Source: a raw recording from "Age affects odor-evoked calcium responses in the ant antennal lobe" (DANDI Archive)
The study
The authors image the antennal lobe of living clonal raider ants (Ooceraea biroi) while giving general odorants, alarm pheromones or paraffin oil solvent, and ask whether odour coding differs between young, nurse-like ants (about two weeks old) and older, forager-like ants (about two months old).

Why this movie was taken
It is one of many recordings across ages and odours, not chosen for what it shows. A 60-day-old worker got 48% isopropanol (a general odorant), triggered from 2.4 to 7.4 s. Another listed recording has the same ant and odour. GCaMP6s in Orco-positive olfactory sensory axons reports calcium in the glomeruli (two-photon). Right antennal lobe; up is lateral, right is anterior, though the picture may be rotated or mirrored. Top row: mean of 4 planes 25-70 µm deep; bottom row: mean of 4 planes 85-130 µm deep. Left: fluorescence, contrast set per row. Right: dF/F against the first 3 volumes (dark grey none, brighter a rise, black a fall). 40 volumes, 1.21 s apart, 0 to 47.18 s; 0.385 µm per pixel. Only 8 of 33 planes are used, so other glomeruli are missed. Planes are aligned in x and y only; depth shifts can cause flicker or mottling, and bleaching slow dimming.

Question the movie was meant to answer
Does calcium in the glomeruli change around the isopropanol stimulus in this older ant, and if so where, when and for how long?

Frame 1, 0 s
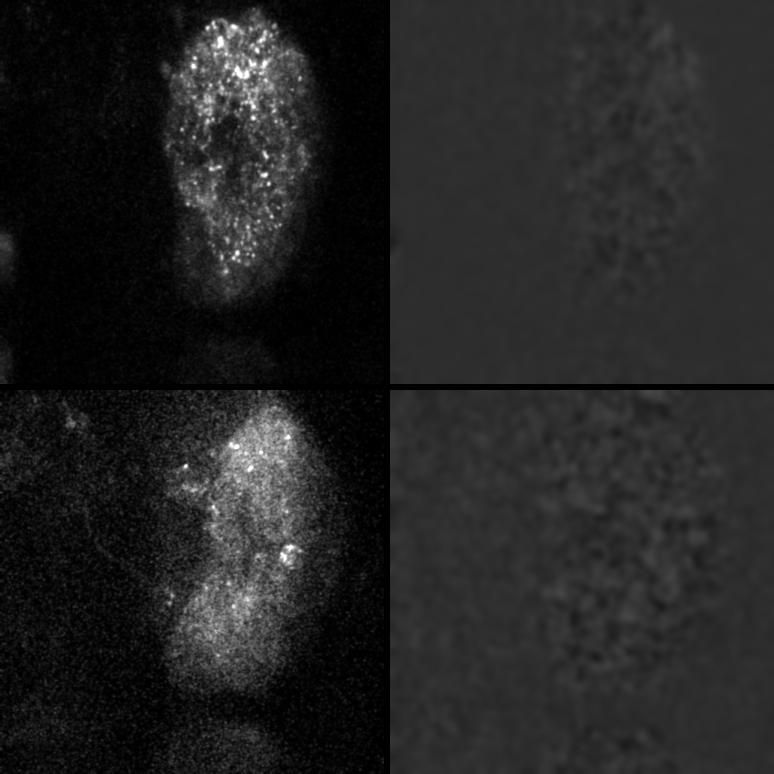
Olfactory sensory neurons in this ant's antenna send their axons into the antennal lobe, where they end in glomeruli, compact knots of synapses with local interneurons and projection neurons. Those partners are unlabelled here; GCaMP6s reports only the Orco-positive sensory axons. Orco is the co-receptor that forms odour-gated channels with the tuned odorant receptors. In insects generally, neurons sharing a receptor converge on the same glomerulus, so an odour becomes a spatial pattern of active glomeruli. Spikes reaching the terminals open calcium channels and drive transmitter release, and GCaMP6s brightens with that calcium. Isopropanol, arriving from about 2.4 s, will test which glomeruli this forager-aged worker recruits.

The lobe is now at rest, before the odour. Labelled axons fill an oval neuropil around a dimmer core in the shallower planes, probably where unlabelled neurites or tracts run. Its many bright specks may be axonal swellings or accumulated indicator, and cannot be taken as activity. The deeper neuropil is more diffuse, with a small bright cluster on one flank. The dF/F shows only fine mottling and no glomerulus-shaped rise, but this volume is part of its own baseline, so steady spontaneous firing would go unseen.

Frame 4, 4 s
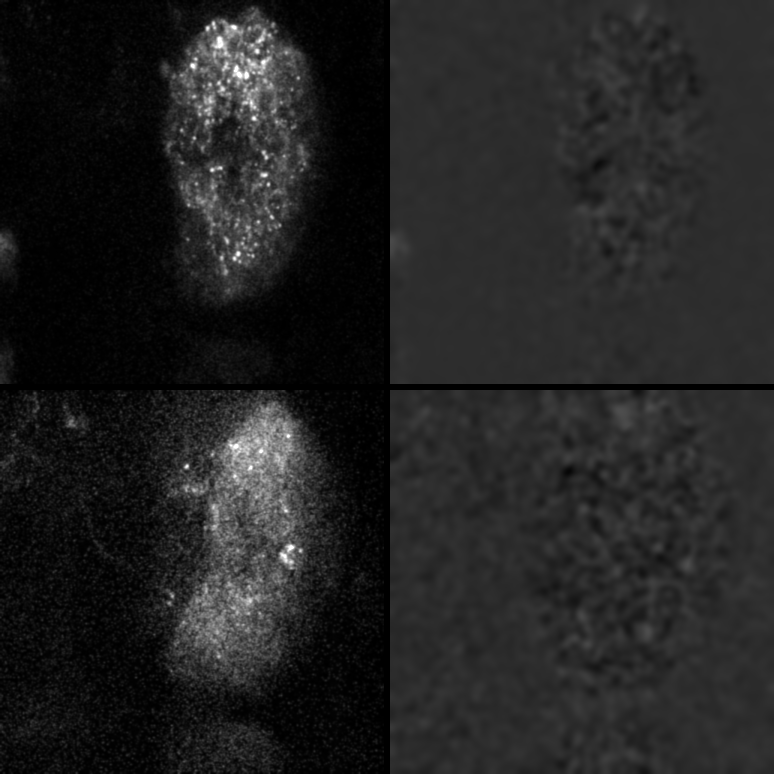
The sensory axons show no clear odour response yet, about 1.2 s after the isopropanol trigger. Neither depth range contains a compact, glomerulus-sized rise in GCaMP6s. Instead, the dF/F is a coarser mixture of small rises and falls across the whole neuropil, leaning slightly toward falls, with the darkest patches along one flank of the shallower lobe. Receptor neurons sharing a glomerulus should brighten together, so this scattered pattern fits a small depth shift better than odour-driven firing. The mottling is also expected to grow here because this is the first volume outside its own baseline.

The silence does not yet mean that these neurons ignore isopropanol. Vapour must travel to the antenna, and GCaMP6s takes time to brighten once calcium enters the terminals. Suppressed firing could also dim axons, but it too should respect glomerular borders, and these falls do not. A faint rise in a structure outside the lobe is too isolated to interpret.

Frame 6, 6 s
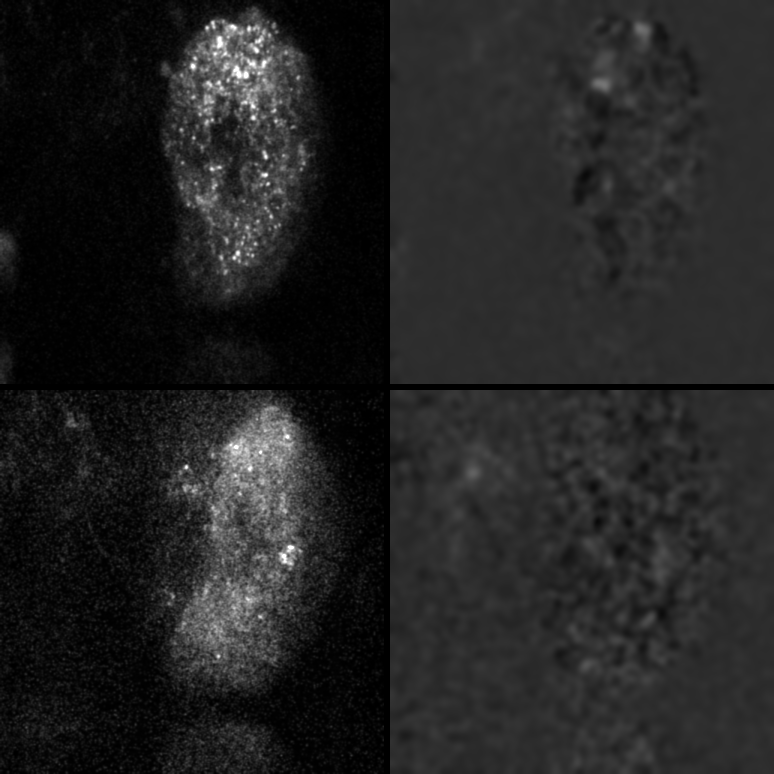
A small set of Orco-positive sensory axons now appears to be answering isopropanol. Two compact rises in GCaMP6s emerge near one end of the shallower lobe (nominally lateral), about 2.4 s after the trigger, and both persist into the next volume while the odour is still on. Each is patch-like, as expected if axons sharing a receptor are firing together into one glomerulus, and the one deeper inside the lobe sharpens as it persists. Calcium is probably building up in these terminals as spikes keep arriving, with the initial silence fitting vapour travel plus indicator delay.

The rises are modest, and falls persist along the neighbouring flank, so a depth shift over bright specks could still contribute. Those falls are too irregular to call inhibition. The deeper neuropil shows only scattered mottling, with no convincing glomerulus. A faint spot outside the lobe also brightens, but its source is unclear. Return toward baseline after odour offset would strengthen the case for a response.

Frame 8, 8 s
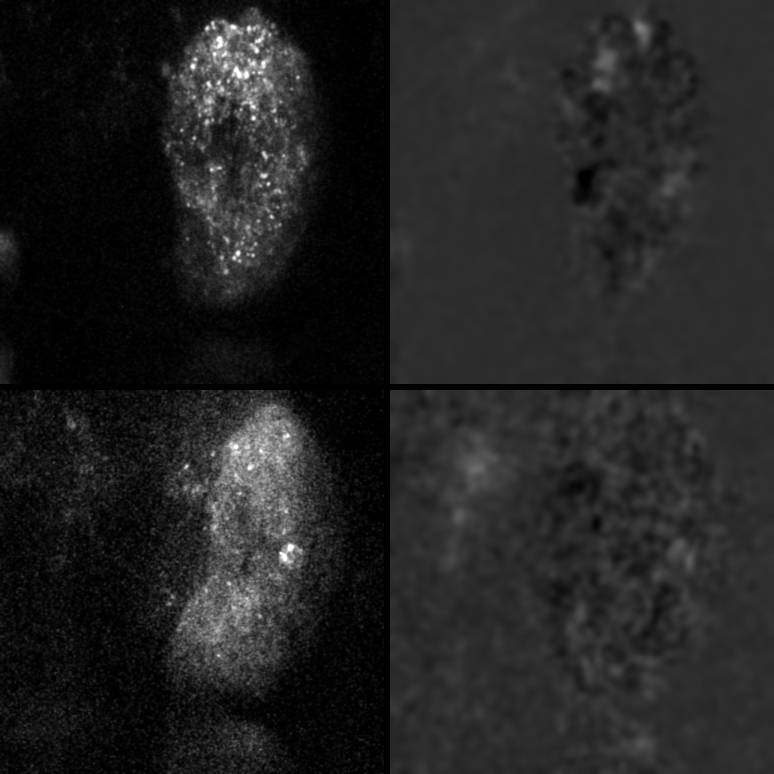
The isopropanol has been off for about a second, yet the sensory axons at the nominally lateral end of the shallower lobe are still loaded with calcium. The outer GCaMP6s rise has kept climbing since 5 s, to roughly a third above baseline. The inner one passed its peak at 6 s, but the signal has spread outward into an adjoining patch that is now at its brightest. Lingering vapour, continued firing and slow calcium clearance could all carry the signal past odour offset.

Tissue movement is present too. The fall on the neighbouring flank has deepened into one compact patch, a weak, broad rise appears on the opposite flank, and the deep bright cluster changes shape. Even so, movement is a weaker account of the outer rise. In this ant's other isopropanol recording the same site brightens by about as much in the same volume, one volume before that recording's coarse shift begins. The inner rise has less support, because there the second rise sits several micrometres away.

A faint structure outside the deeper lobe, brightening since about 5 s, gains a tail. It could be a labelled process responding to the odour or one entering the imaged planes. The deeper neuropil still shows no convincing glomerular response.

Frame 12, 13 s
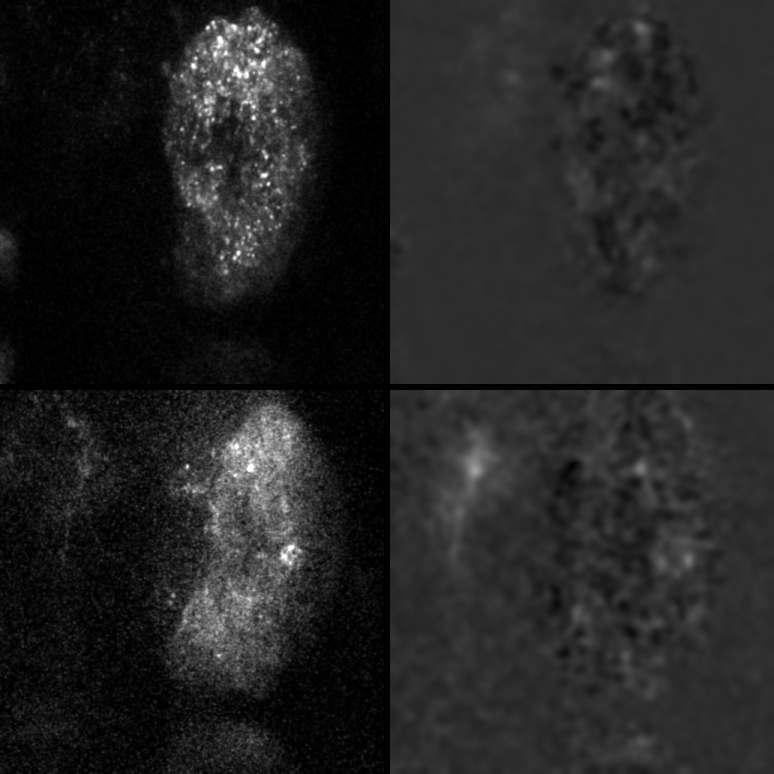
The lateral sensory axons hold much of their calcium more than 5 s after isopropanol ends. The outer GCaMP6s rise peaks near 10 s at about a third above baseline and is still above a fifth at 13 s. The inner rise has fallen to a little over half its peak and is breaking into smaller patches. Such slow, uneven decay is compatible with a sensory response. In Drosophila, calcium in sensory axons can also outlast a 10 s odour (PMC5960692).

The neighbouring flank fall weakens at 10 s, partly returns at 11 s and is gone by 13 s, while the outer rise persists. The two therefore do not share one time course, so a single depth movement does not easily explain both. The flank fall itself probably does reflect shifting tissue, though reduced activity cannot be excluded.

In the deeper planes, a rise around the bright axonal cluster broadens and a small bright spot appears in the lateral part by 12 to 13 s, both too late for a direct response. The tailed structure outside the lobe dims at 11 s and then brightens strongly as a thin process. Movement into the planes or activity in a labelled process could each do this.

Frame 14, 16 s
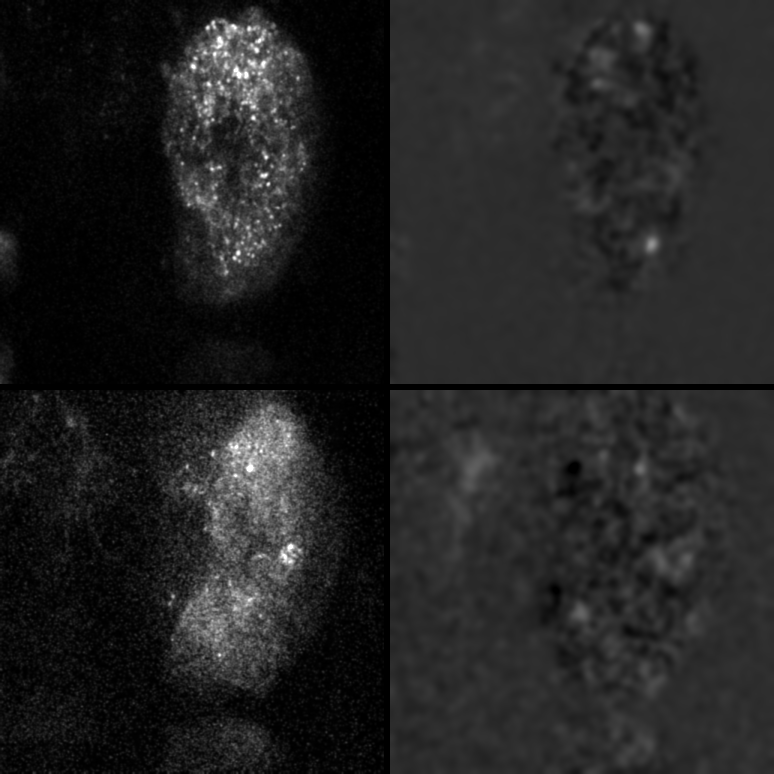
The lateral sensory axons still carry their early calcium signal at 16 s. The outer GCaMP6s rise stays at about a quarter above baseline and the inner one at roughly an eighth, so the candidate isopropanol response is decaying slowly instead of ending with the odour.

A different set of axons, near the nominally medial end of the shallower lobe, may now be firing. A GCaMP6s rise appears there at 15 s and doubles by 16 s into a compact, bright spot. Its size would suit part of a glomerulus, but it begins about 7 s after isopropanol ended, so spontaneous firing or a bright swelling moving into the imaged planes seems likelier than a direct odour response.

The flank fall remains nearly absent, though a dark streak persists nearer the medial end at 15 s. In the deeper planes, a faint medial rise also appears at 15 to 16 s, while the process outside the lobe dims steadily. The bright cluster's rise spreads beside fresh dark spots, so depth movement probably contributes there.

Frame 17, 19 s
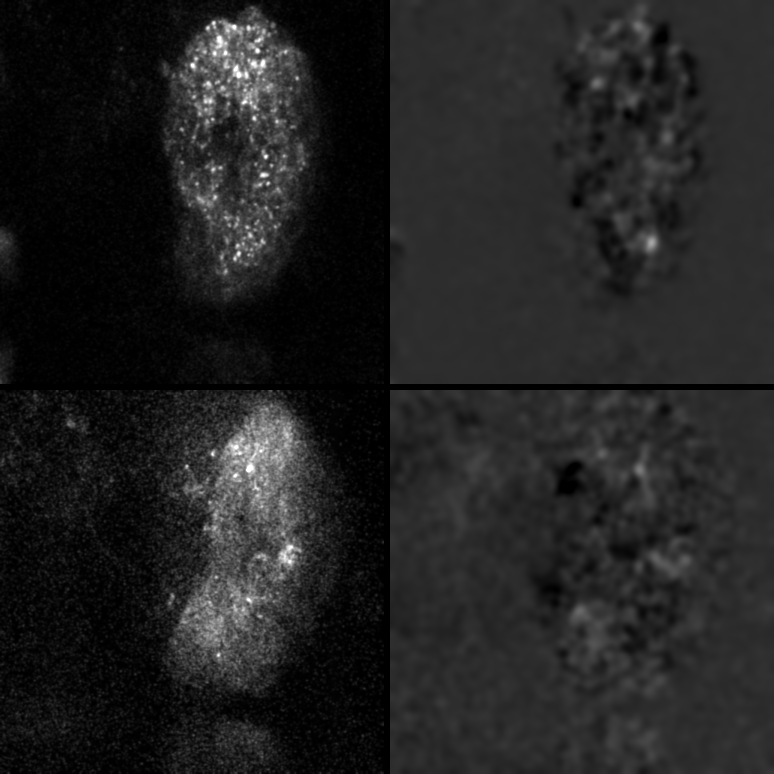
The sensory axons at the nominally medial end of the shallower lobe hold their GCaMP6s rise, still compact and in the same place from 16 to 19 s. A single brief burst should be fading by now, so either these axons keep firing or a bright swelling has settled into the imaged planes. Bright specks stand out there that were not distinct at rest, as either a subset of active axons or newly imaged swellings would produce. Its onset long after isopropanol argues against a direct odour response. At the lateral end, the outer rise is still about a quarter above baseline and the inner one about half as strong.

The tissue has probably shifted in depth again. By 19 s the shallower neuropil carries stronger interleaved rises and falls, the flank fall has returned, and the deeper neuropil has a slightly different outline. In those deeper planes, a dark spot on one flank grows while the process outside the lobe nearly vanishes. A rise in the medial deep neuropil thins at 18 s, then spreads into a loose patch at 19 s. It is broad enough for a glomerulus, but appears alongside the shift and is not yet convincing.

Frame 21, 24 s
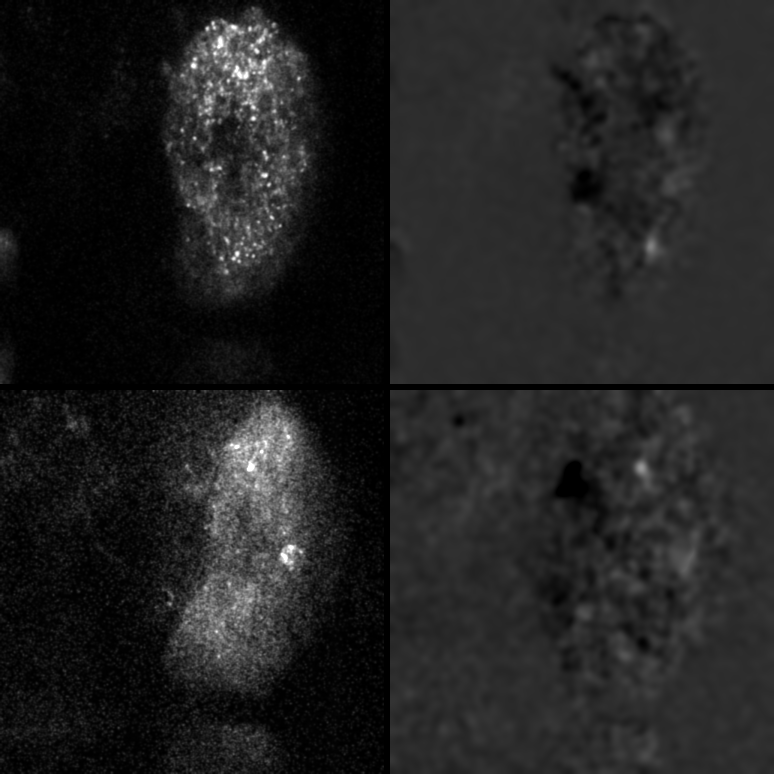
The lateral sensory axons now let go of their calcium. The outer GCaMP6s rise, still about a fifth above baseline at 21 to 22 s, falls to a few percent by 24 s, nearly 17 s after isopropanol ended, and the inner one is also close to baseline. The candidate response has thus outlasted the odour by many seconds. No delayed wave recruits other glomeruli.

At the medial end of the shallower lobe, the later rise dims around 21 to 22 s but stays in place, narrower, through 24 s. Repeated spontaneous firing could sustain it, but so could a bright axonal swelling held in the imaged planes.

As the fine mottling eases by 24 s, the compact flank fall deepens again, with weak, broad rises opposite. This repeats the 8 s arrangement without odour, so a recurring tilt or depth shift probably explains it better than inhibition.

In the deeper planes, the loose medial patch shrinks to a spot and nearly fades, weakening the case for an active glomerulus. The bright cluster looks rounder and keeps its rise, while flecks just outside the lobe dim as the nearby fall enlarges, probably through changing focus.

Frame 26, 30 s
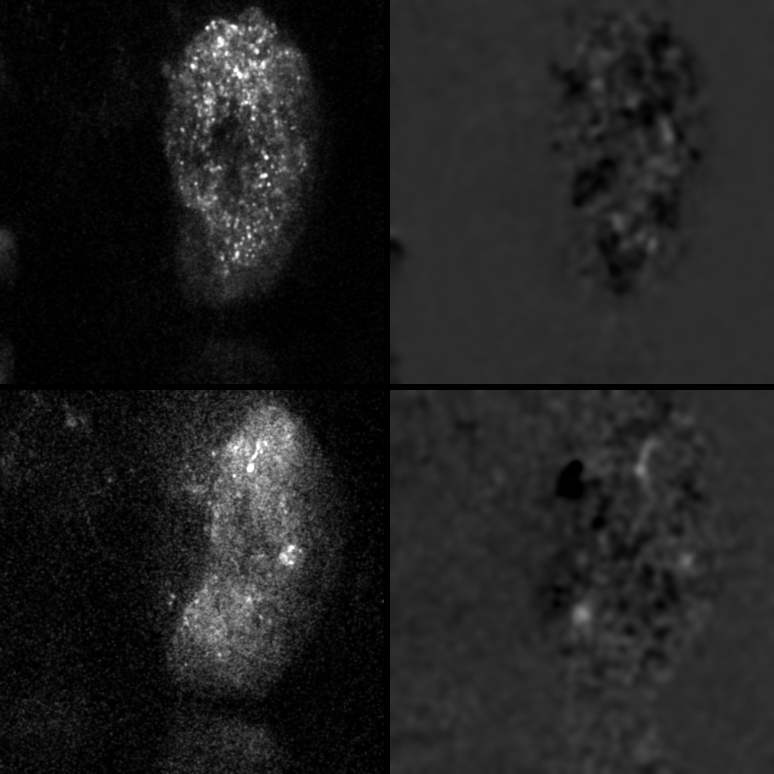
Sensory axons in the medial deep neuropil may be firing again, but about 21 s after isopropanol ended this is probably not a direct odour response. A GCaMP6s rise regrows where the loose patch had faded to a faint spot by 24 s. It is a weak streak at 25 s, strengthens at 28 s, and becomes compact and holds through 29 and 30 s. The return to one place makes spontaneous activity in a glomerulus, or part of one, more plausible than I allowed at 24 s, though recurring tissue movement could also repeat it.

Movement clearly remains a rival. In the deeper lobe's lateral part, a thin, curved, axon-like process sharpens beside a bright spot, more as if it is entering the imaged planes than filling with calcium. The bright cluster's rise meanwhile shrinks. In the shallower lobe, coarse mottling surges at 28 s, eases at 29 s and returns at 30 s, breaking up the persistent medial rise, so that rise now looks even more dependent on depth.

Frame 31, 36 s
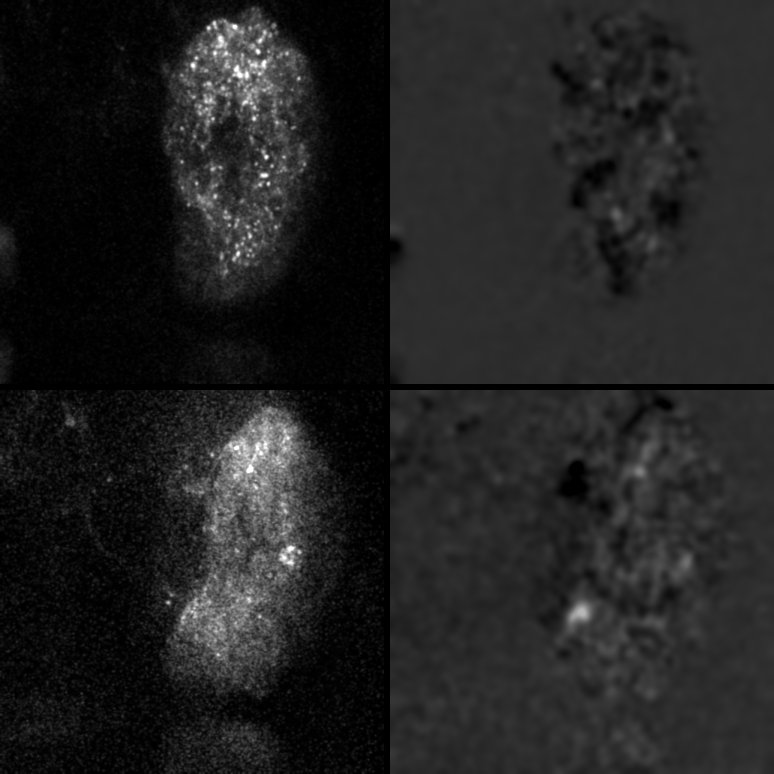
Sensory axons at the margin of the medial deep neuropil keep gaining GCaMP6s signal, nearly 29 s after isopropanol ended. Their compact rise almost doubles from 30 to 33 s, then holds to 36 s, becoming slightly bent. Sustained spontaneous firing in one glomerulus, or part of one, could maintain calcium this long, whereas a direct odour response should be fading.

The timing does not settle the cause. The axons lie at the lobe's edge, where a slow drift could bring brighter neuropil over a dim baseline, and new bright specks and streaks are emerging along that margin. The curved process in the lateral deep lobe flickers but is still visible beside its bright spot at 36 s. A dark streak newly lining the lateral border at 36 s suggests the lobe has shifted. Drift into the planes is therefore at least as likely as firing.

In the shallower lobe, mottling stays coarse, strengthens at 35 s and eases at 36 s, with the flank fall persisting and no new glomerular rise. The earlier lateral rises are now at baseline.

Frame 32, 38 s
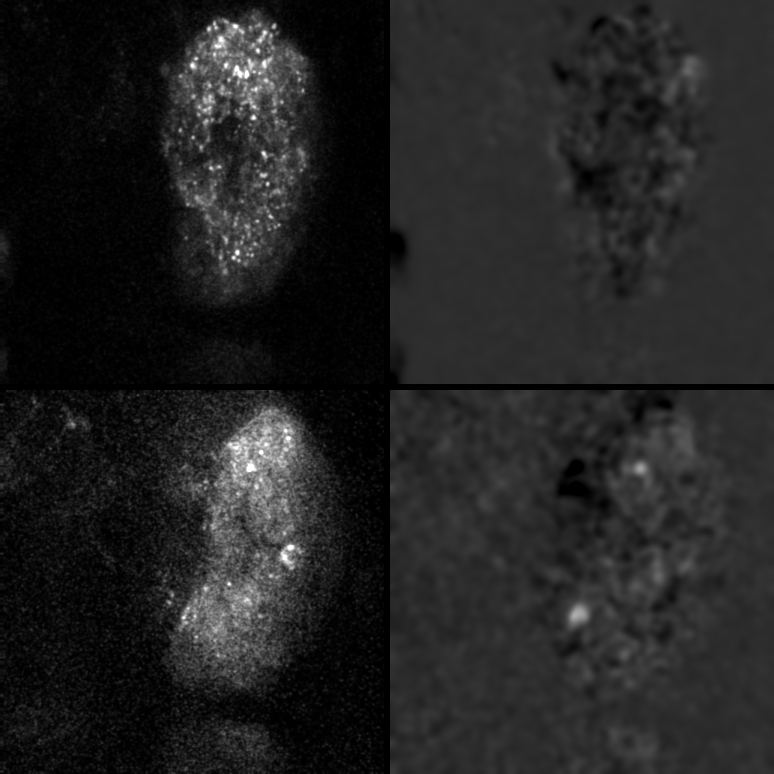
The tissue around the sensory axons has probably shifted in depth again, about 30 s after isopropanol ended. In a single volume, the flank fall in the shallower lobe keeps its depth but loses its compact outline, the coarse mottling becomes finer, and a rise of nearly a fifth appears along the nominally anterolateral margin. The medial GCaMP6s rise, already weak since 30 s, is barely distinguishable. Calcium is unlikely to change across so many unrelated sites at once. The curved process in the lateral deep lobe fades and the deep bright cluster opens into a crescent, as if both were cut at another level.

The axons at the medial deep margin keep their rise through this shift, but it becomes smaller and rounder. Bright specks lie at the same place in the fluorescence, so a few swellings drifting into the planes seem at least as likely as a firing glomerulus. The lateral deep spot, now rounder and brighter, also coincides with one bright speck, which makes it a poor candidate for glomerular activity.

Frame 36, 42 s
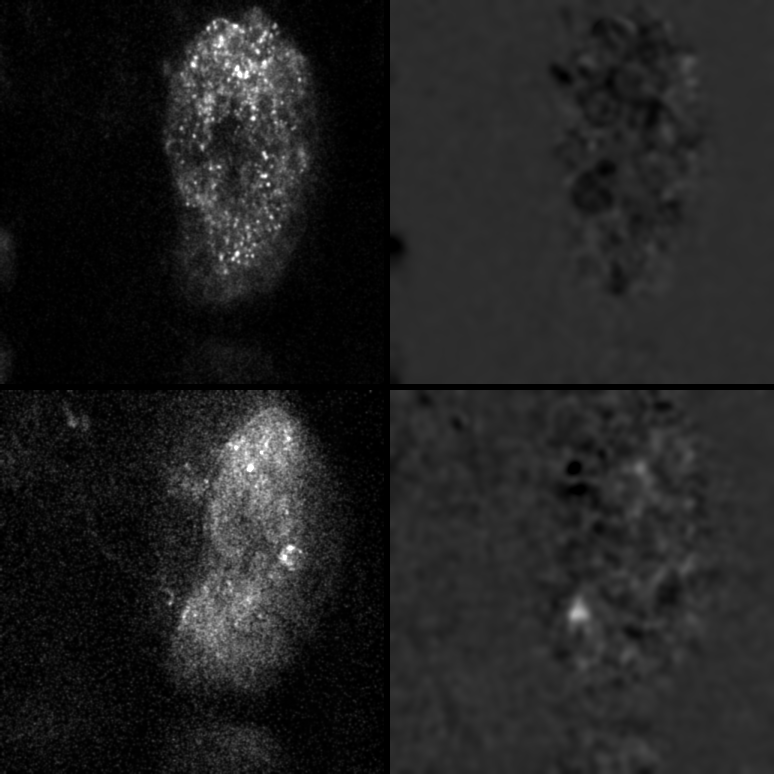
The sensory axons at the medial deep margin keep their raised GCaMP6s signal almost 35 s after isopropanol ended. From 38 to 42 s their rise stays about as bright while changing from a rounded spot to a small wedge. No decay is visible over several seconds, so the signal reflects either sustained firing or, as I think at least as likely, labelled swellings that have settled into the imaged planes. It is not the time course of a direct odour response. The lateral deep spot fades gradually, though its speck is still visible in the fluorescence, as a small focus change could produce.

In the shallower lobe, the anterolateral rise persists through the interval but weakens. Its abrupt start with the shift suggests displaced tissue more than firing. The flank fall is somewhat shallower, and by 42 s is a rounded, roughly glomerulus-sized patch, with other faint rounded outlines nearby. Lower resting activity in one glomerulus could produce this shape, but its presence through repeated shifts, without odour, favours glomerular neuropil sitting at another depth, perhaps with some bleaching. No further glomerular rise appears.

